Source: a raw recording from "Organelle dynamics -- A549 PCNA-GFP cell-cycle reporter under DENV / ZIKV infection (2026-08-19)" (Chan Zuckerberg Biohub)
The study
Live A549 human lung adenocarcinoma cells, endogenously tagged with PCNA-GFP (a cell-cycle reporter that marks S-phase replication foci), were left uninfected (well B2) or infected with Dengue (B3) or Zika virus (B4), each at MOI 5, and imaged in 3D on the mantis label-free and light-sheet microscope. There are 25 fields per condition, one well each; the collection lets cell-cycle state and cell appearance be compared between conditions.

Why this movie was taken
It is one field of the Zika well, not chosen for its content. Left: PCNA-GFP fluorescence (white), an archive projection that may not span the full cell depth, shown at gamma 0.55 with fixed contrast; the brightest parts can saturate. Right: label-free phase of the same field, one plane. 67 frames, 30 min apart, from 5 to 38 h after infection; 0.227 µm per pixel (1194 by 832 pixels). No channel reports which cells are infected. Bleaching, drift and focus are uncorrected. Fields of one well can overlap, so they are not independent replicates. The machine-predicted nucleus and membrane channels are not shown.

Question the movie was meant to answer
How do the PCNA signal, cell cycle and appearance of cells in a Zika-exposed well behave over this period, and do they differ from uninfected and Dengue fields?

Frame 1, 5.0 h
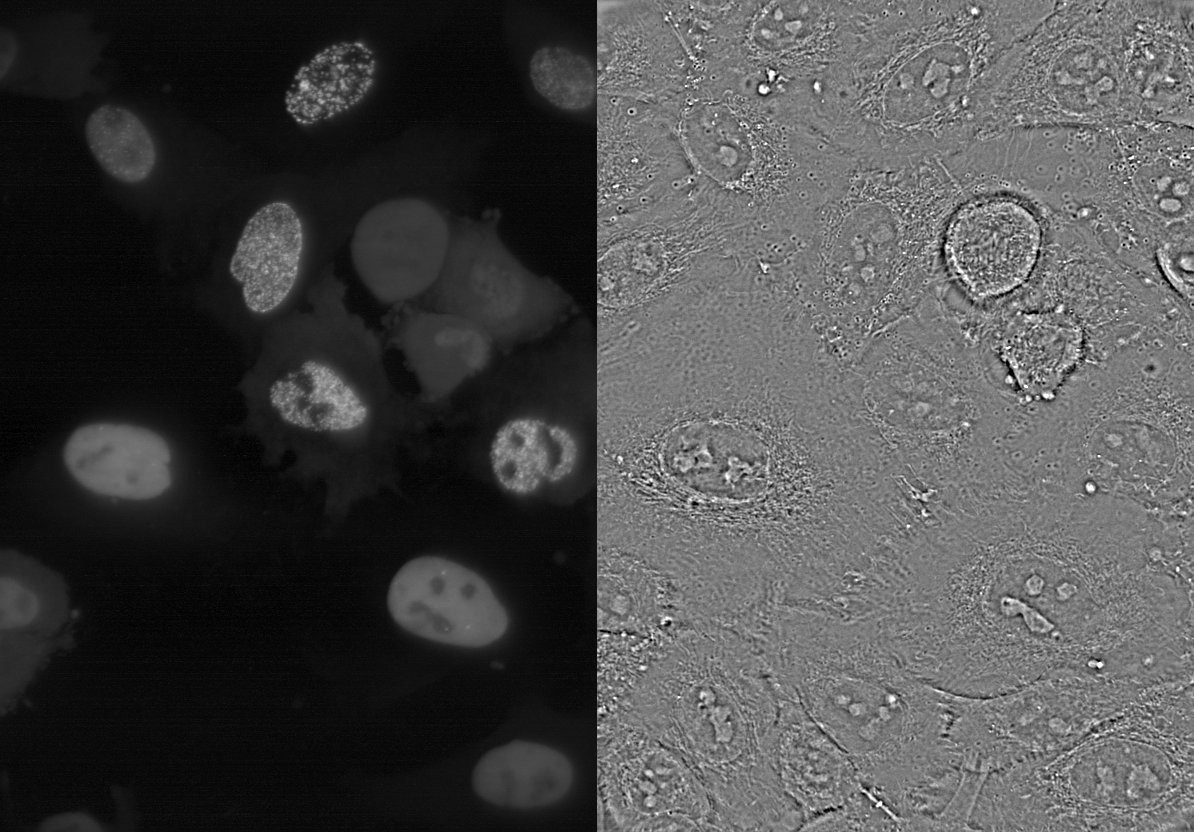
These A549 lung carcinoma cells carry GFP on PCNA, the sliding clamp that tethers DNA polymerase to its template. PCNA gathers at replication sites in S phase, stays diffuse in the nucleus in G1 and G2, and spreads through the cell when the nuclear envelope breaks down in mitosis. In other work, Zika enters by endocytosis, replicates its RNA on remodelled ER and can perturb the cell cycle. The experiment asks whether cycling and cell appearance change over the next 33 h.

At 5 h the population is asynchronous. At least four nuclei are in S phase: some are packed with fine foci, as in early to mid S, while one near the top has coarser, sparser foci, suggesting a later stage. Large, evenly labelled nuclei with dark nucleoli are in G1 or G2, probably G2 where brightest. One rounded cell has signal throughout and no nuclear boundary, consistent with mitosis. Its smaller, ruffled neighbour has cytoplasmic signal around a faint nucleus, so it could be leaving mitosis or be unwell. Several nuclei visible in phase have little PCNA signal; they may be quiescent or express little reporter. Most cells are flat, with distinct nucleoli and granular perinuclear cytoplasm. No widespread damage is evident, but infection cannot be assigned to any cell.

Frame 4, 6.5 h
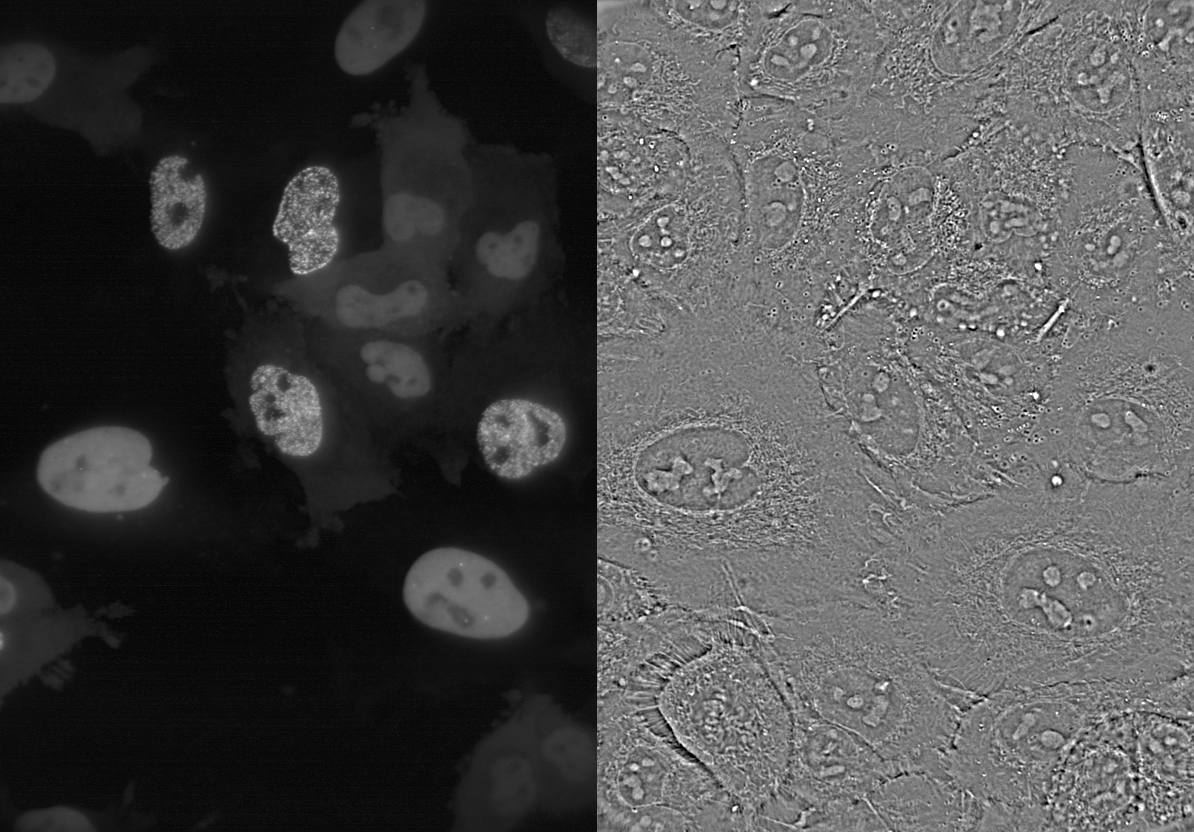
The cells are cycling briskly, with no visible block in division 1.5 h on. The rounded cell was mitotic: it split within 30 min, and its daughters have flattened while PCNA builds up in their re-formed nuclei, as expected when import resumes in early G1. Its ruffled neighbour also spread and regained a clear, lobed nucleus, so it was probably leaving mitosis rather than unwell. The evenly labelled cell at the lower edge rounded, released PCNA through the cell and divided, confirming it had been in G2.

The nucleus with coarse foci lost nearly all of them by 6.0 h, so it has probably finished S phase and entered G2. A dim nucleus developed strong foci by 5.5 h, probably entering S. Three other nuclei keep replicating, and the two large, bright ones remain G2-like.

A PCNA-dark cell formed a metaphase plate, and another is rounding now, so absent signal does not mean quiescence; these cells probably express little or no reporter.

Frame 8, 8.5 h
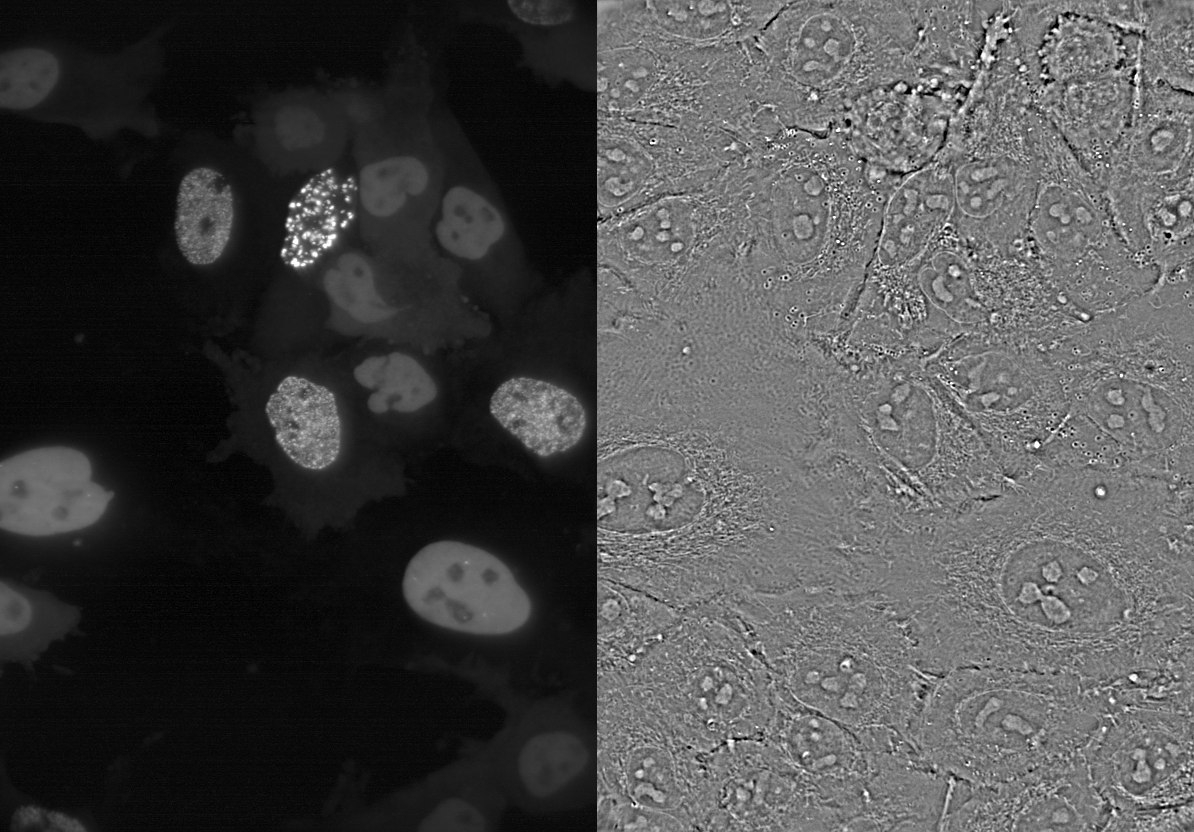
Cells in this field are still moving through S phase and into mitosis, with no general arrest visible at 8.5 h. The clearest progression is in one replicating nucleus: its many fine foci have become fewer, larger and much brighter, mostly between 7.5 and 8.5 h. This marks the shift to later S, when clustered, late-firing domains (heterochromatin, in other work) are copied. Its three neighbours keep fine foci, so they lag behind, and a nucleus at the lower edge gained foci by 7.5 h, probably entering S.

The even, G2-like nucleus at the top disappeared as a round cell with diffuse PCNA appeared beside it at 8.0 h, so it probably entered mitosis. By 8.5 h that cell is ruffled, and PCNA marks at least one faint, re-forming nucleus. A PCNA-dark cell rounded alongside it.

Earlier daughters have rounder, slightly brighter nuclei, as import continues in G1. The two large nuclei remain unchanged; prolonged G2 is one possibility, though G1 is not excluded.

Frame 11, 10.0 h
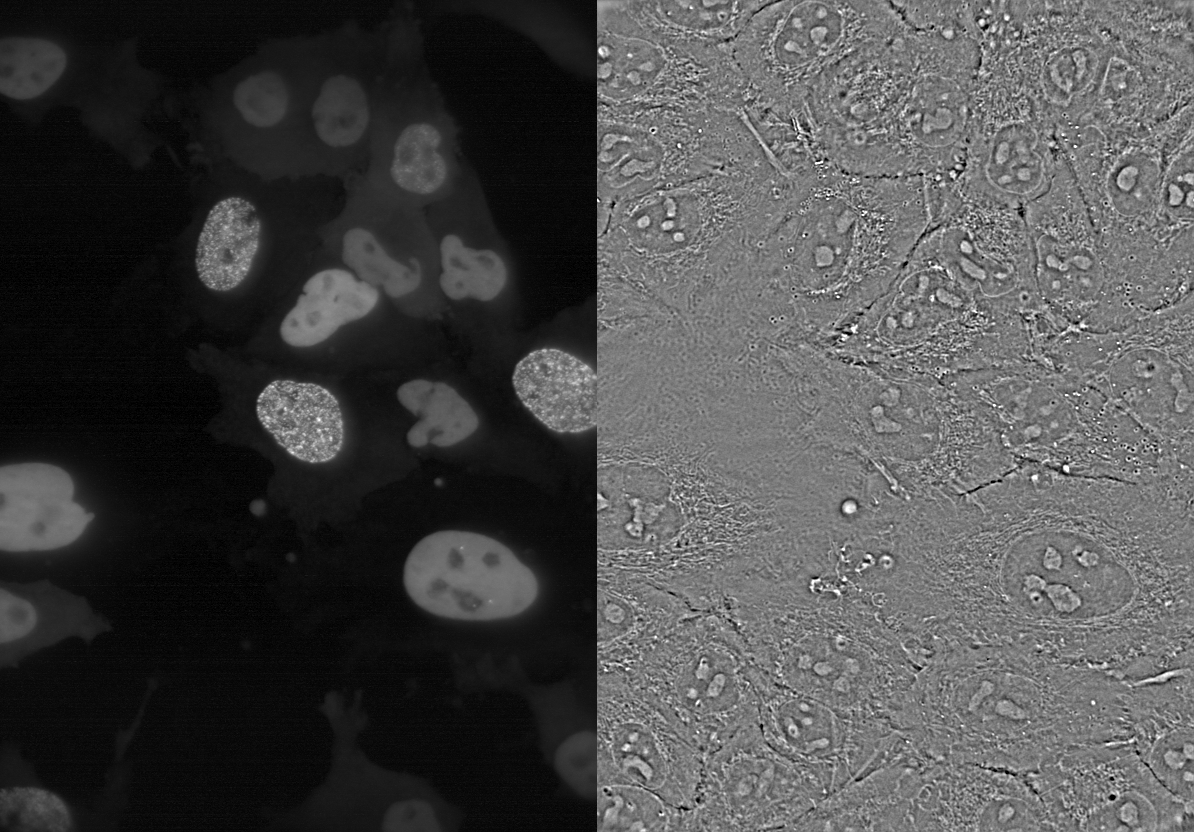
One nucleus has finished copying its genome. Its large late-S foci collapsed between 8.5 and 9.0 h, leaving a few pinpoints, and by 9.5 h PCNA was bright and even around dark nucleoli. This supports the earlier late-S reading: as the last domains finish, clamps are probably unloaded back into the nucleoplasmic pool, and the cell enters G2.

A neighbouring, previously even nucleus became finely speckled by 10.0 h, probably starting S. The three fine-foci nuclei are still replicating, and the left one's foci are more distinct.

The mitotic cell at the top now has two separate, rounded nuclei refilling with PCNA, confirming nuclear division. No clear border is visible between them, so I can't tell whether cytokinesis is complete. The PCNA-dark cell beside it has given way to two flattened neighbours, consistent with division. The two large nuclei remain even apart from a few tiny foci in one, which could be residual replication or repair. Replication and division therefore continue in this Zika-exposed field.

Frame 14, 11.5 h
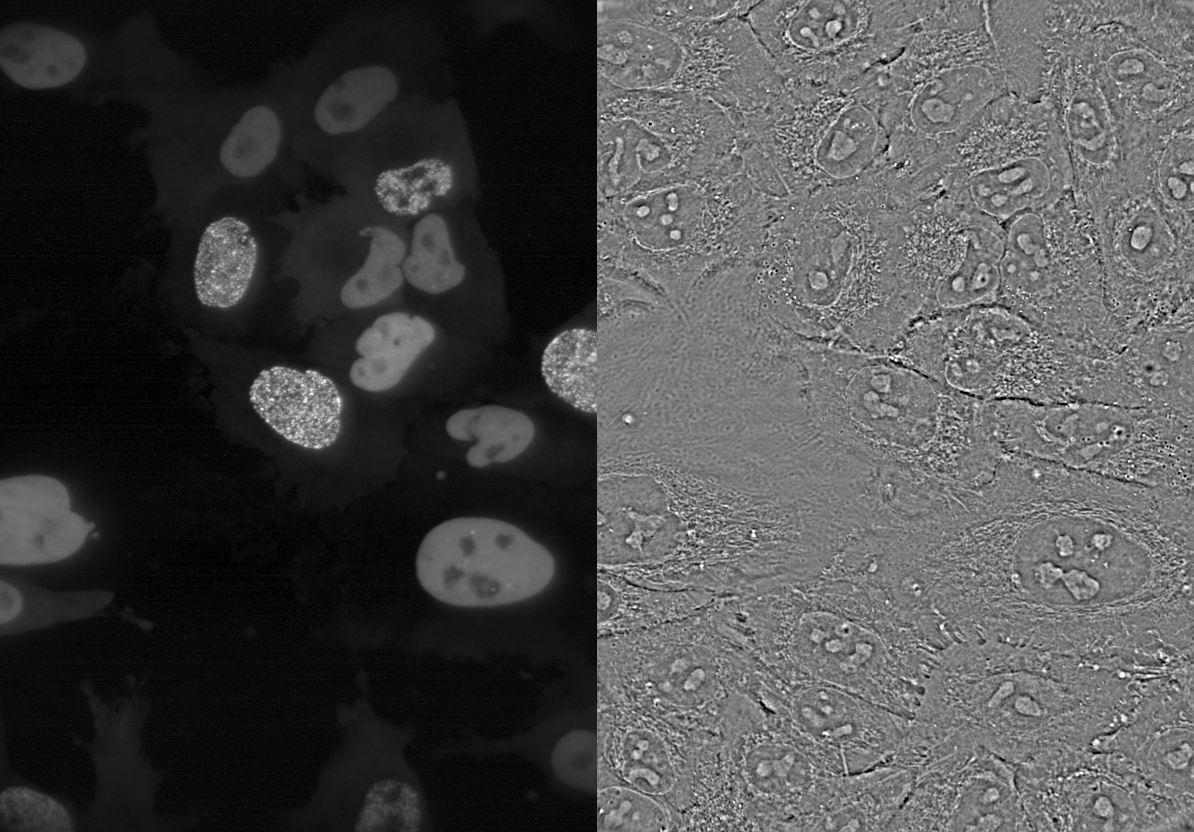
Two more cells are beginning to copy their DNA, so entry into S phase continues in this field at 11.5 h. The finely speckled nucleus near the top developed strong foci by 10.5 h and has kept them, confirming that it entered S. Its nucleoplasm between foci dimmed as they brightened, which fits PCNA moving from the soluble pool onto replicating chromatin. A faint, even nucleus at the lower edge followed, with foci by 11.0 h that are clearer now.

The three longer-running S-phase nuclei still carry dense, fine foci. At least 6.5 h of replication is not obviously slow, since S phase takes roughly 8 h in many cultured human cells. The cell that finished S at about 9 h still has even PCNA and has not rounded, as expected in G2.

The daughter nuclei at the top have enlarged a little and moved apart, which favours two separate cells. No new mitotic cell is evident, but 1.5 h in one small field is too short to suggest a block.

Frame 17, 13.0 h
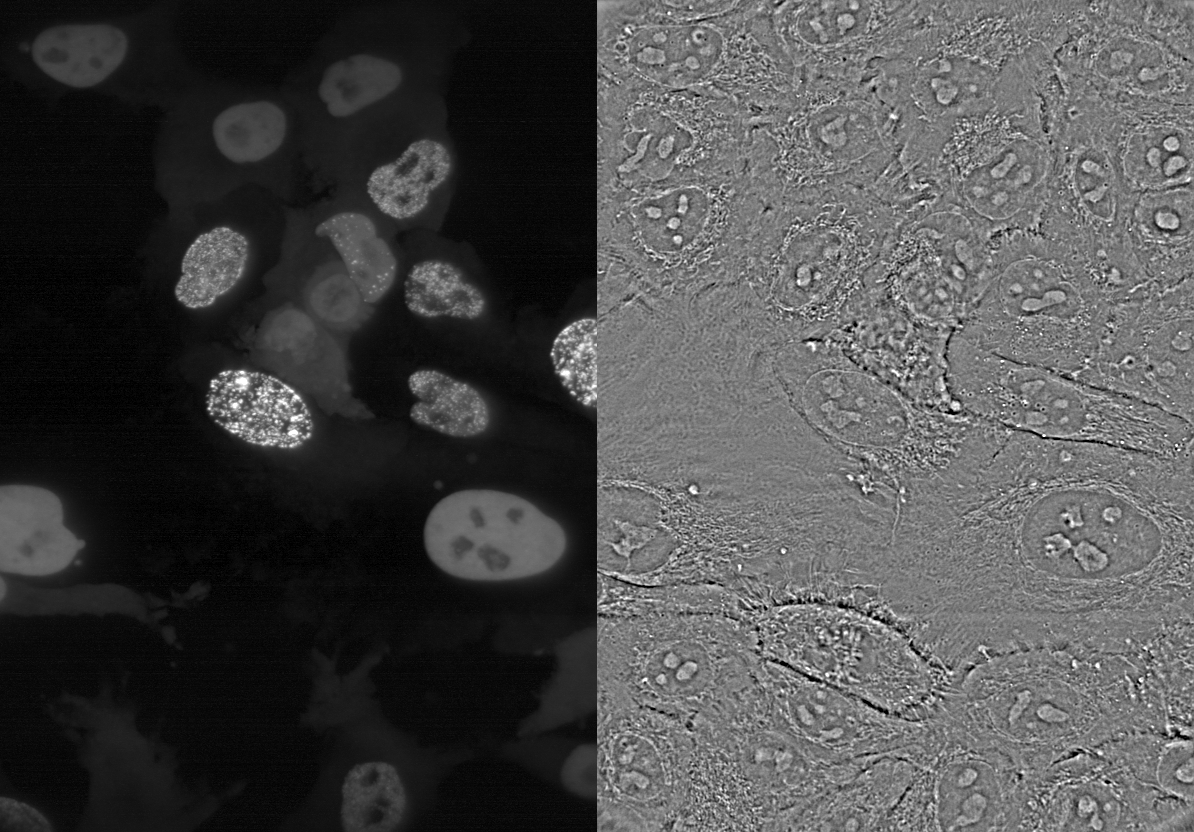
One cell has completed G2 and divided, while others enter S phase, so both transitions still work in this Zika-exposed field at 13 h. The bright, even, lobed nucleus, probably the one that finished S near 9 h, lost its boundary by 12.0 h as the cell rounded and PCNA spread throughout it. Two ruffled daughters appeared by 12.5 h and now have faint, re-forming nuclei, placing G2 at about 2.5 to 3 h if the identification is right.

Three even nuclei have gained foci: one by 12.0 h, the C-shaped one between 12.5 and 13.0 h, and a crescent-shaped one with only sparse points so far. The first two have probably started S; the third may be firing its first origins.

The brightest S-phase nucleus has developed large clusters among its fine foci since 12.5 h, suggesting mid-to-late S, and its neighbour at the field's edge is coarsening too. Near the bottom, a PCNA-dark cell is retracting and its nucleus has become clumpy, probably early mitosis. The two large nuclei remain even.

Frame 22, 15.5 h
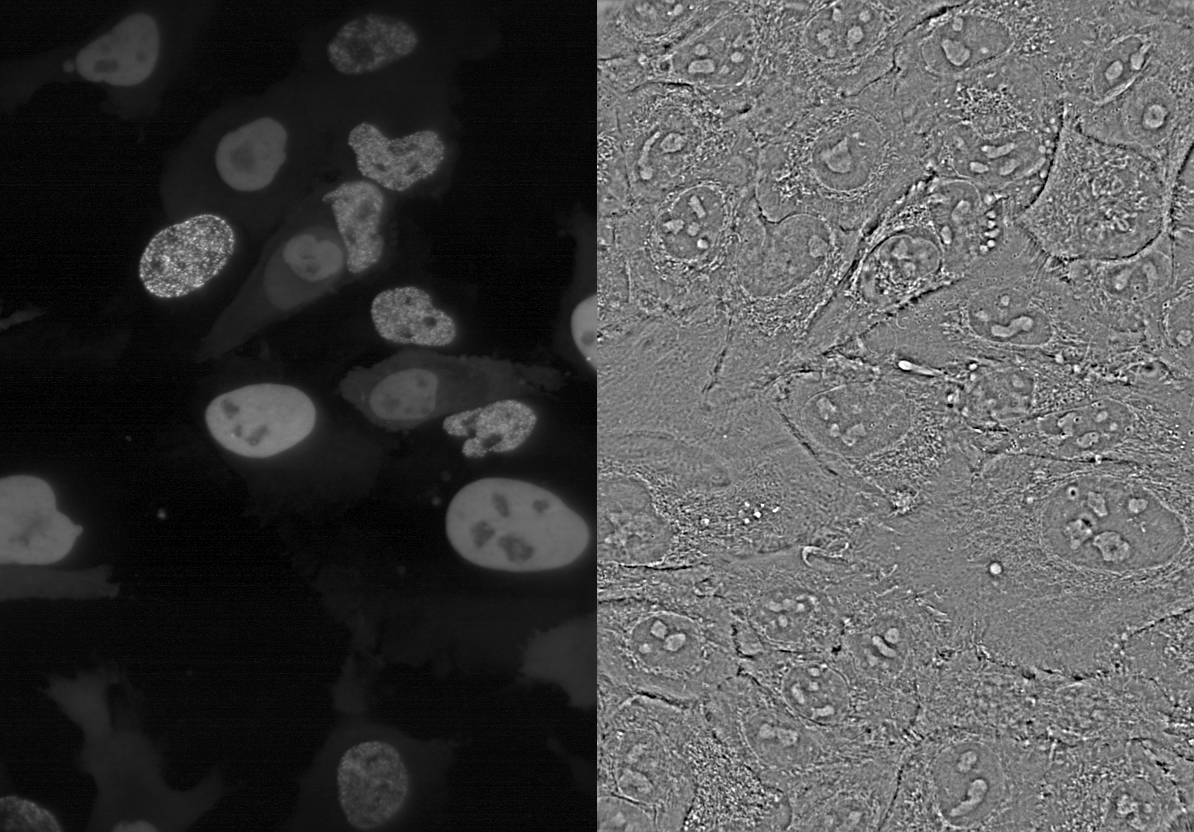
Two cells finished replicating almost together. The brightest S-phase nucleus and its neighbour at the field's edge merged their foci into fewer, larger clusters by 14.0 h, then lost nearly all of them by 14.5 h. Even PCNA with a few pinpoints remained, and those had faded by 15.0 h. Clamps were probably unloaded as the last late-replicating domains finished, so both cells should now be in G2.

The crescent-shaped nucleus had strong foci by 13.5 h, confirming S-phase entry, and an even nucleus near the top followed by 14.0 h. The left-hand nucleus is still replicating. The daughters of the 12 h division have flattened, and their nuclei are refilling with PCNA.

The clumpy PCNA-dark cell appears to have divided, leaving two nuclei. Another showed paired chromosome plates at 15.0 h, consistent with anaphase, and a third is now retracting with clumped chromatin.

The two large nuclei have stayed essentially even for over 10 h, much longer than the roughly 3 h G2 estimated here, so arrest or a long G1 is plausible; nothing ties this to Zika.

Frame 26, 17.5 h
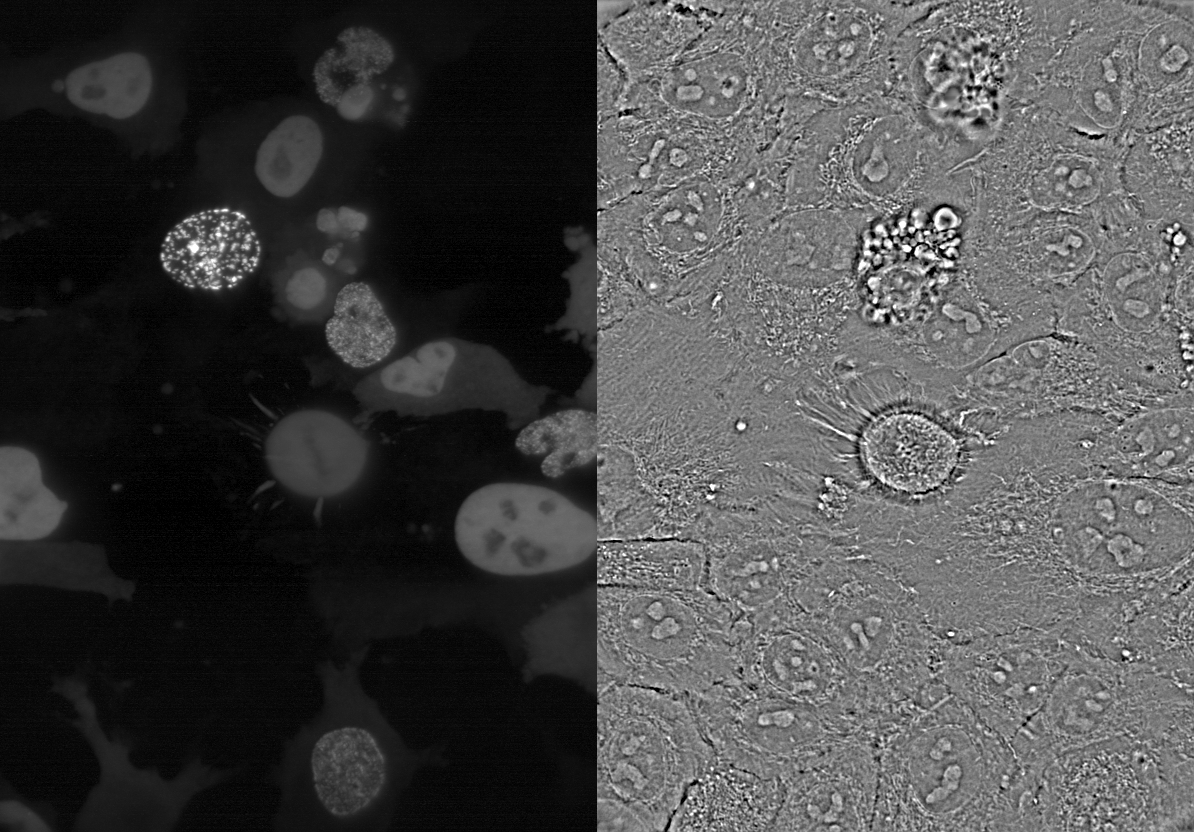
Cell death has now appeared alongside continued cycling. The curved nucleus near the top, which entered S at about 10.5 h, still carried replication foci at 16.0 h, but by 16.5 h it had broken into smooth PCNA-filled fragments inside a cluster of blebs, as in apoptosis. The C-shaped nucleus beside the large one is a different cell and is still replicating. Near the field's centre, the crescent-shaped nucleus's foci faded gradually from about 15.5 h until the signal was almost even at 17.0 h, then it fragmented by 17.5 h. That was only 3 to 4 h after S entry and no large late clusters formed, so replication probably stalled rather than finished. The adjacent young daughter has retracted around a small, round nucleus; its fate is unclear. Zika could contribute, but so could replication stress, light exposure or background death.

The bright nucleus that left S at about 14.5 h is now in metaphase: PCNA fills the rounded cell but is excluded from a central chromosome plate, supporting a G2 of roughly 3 h. Its edge neighbour rounded and now has ruffled, PCNA-filled cytoplasm, probably mitotic exit. The clumped PCNA-dark cell apparently divided by 16.0 h.

The left-hand nucleus has reached late S, its foci merging into bright clusters over a dimmed nucleoplasm. The two large nuclei remain even.

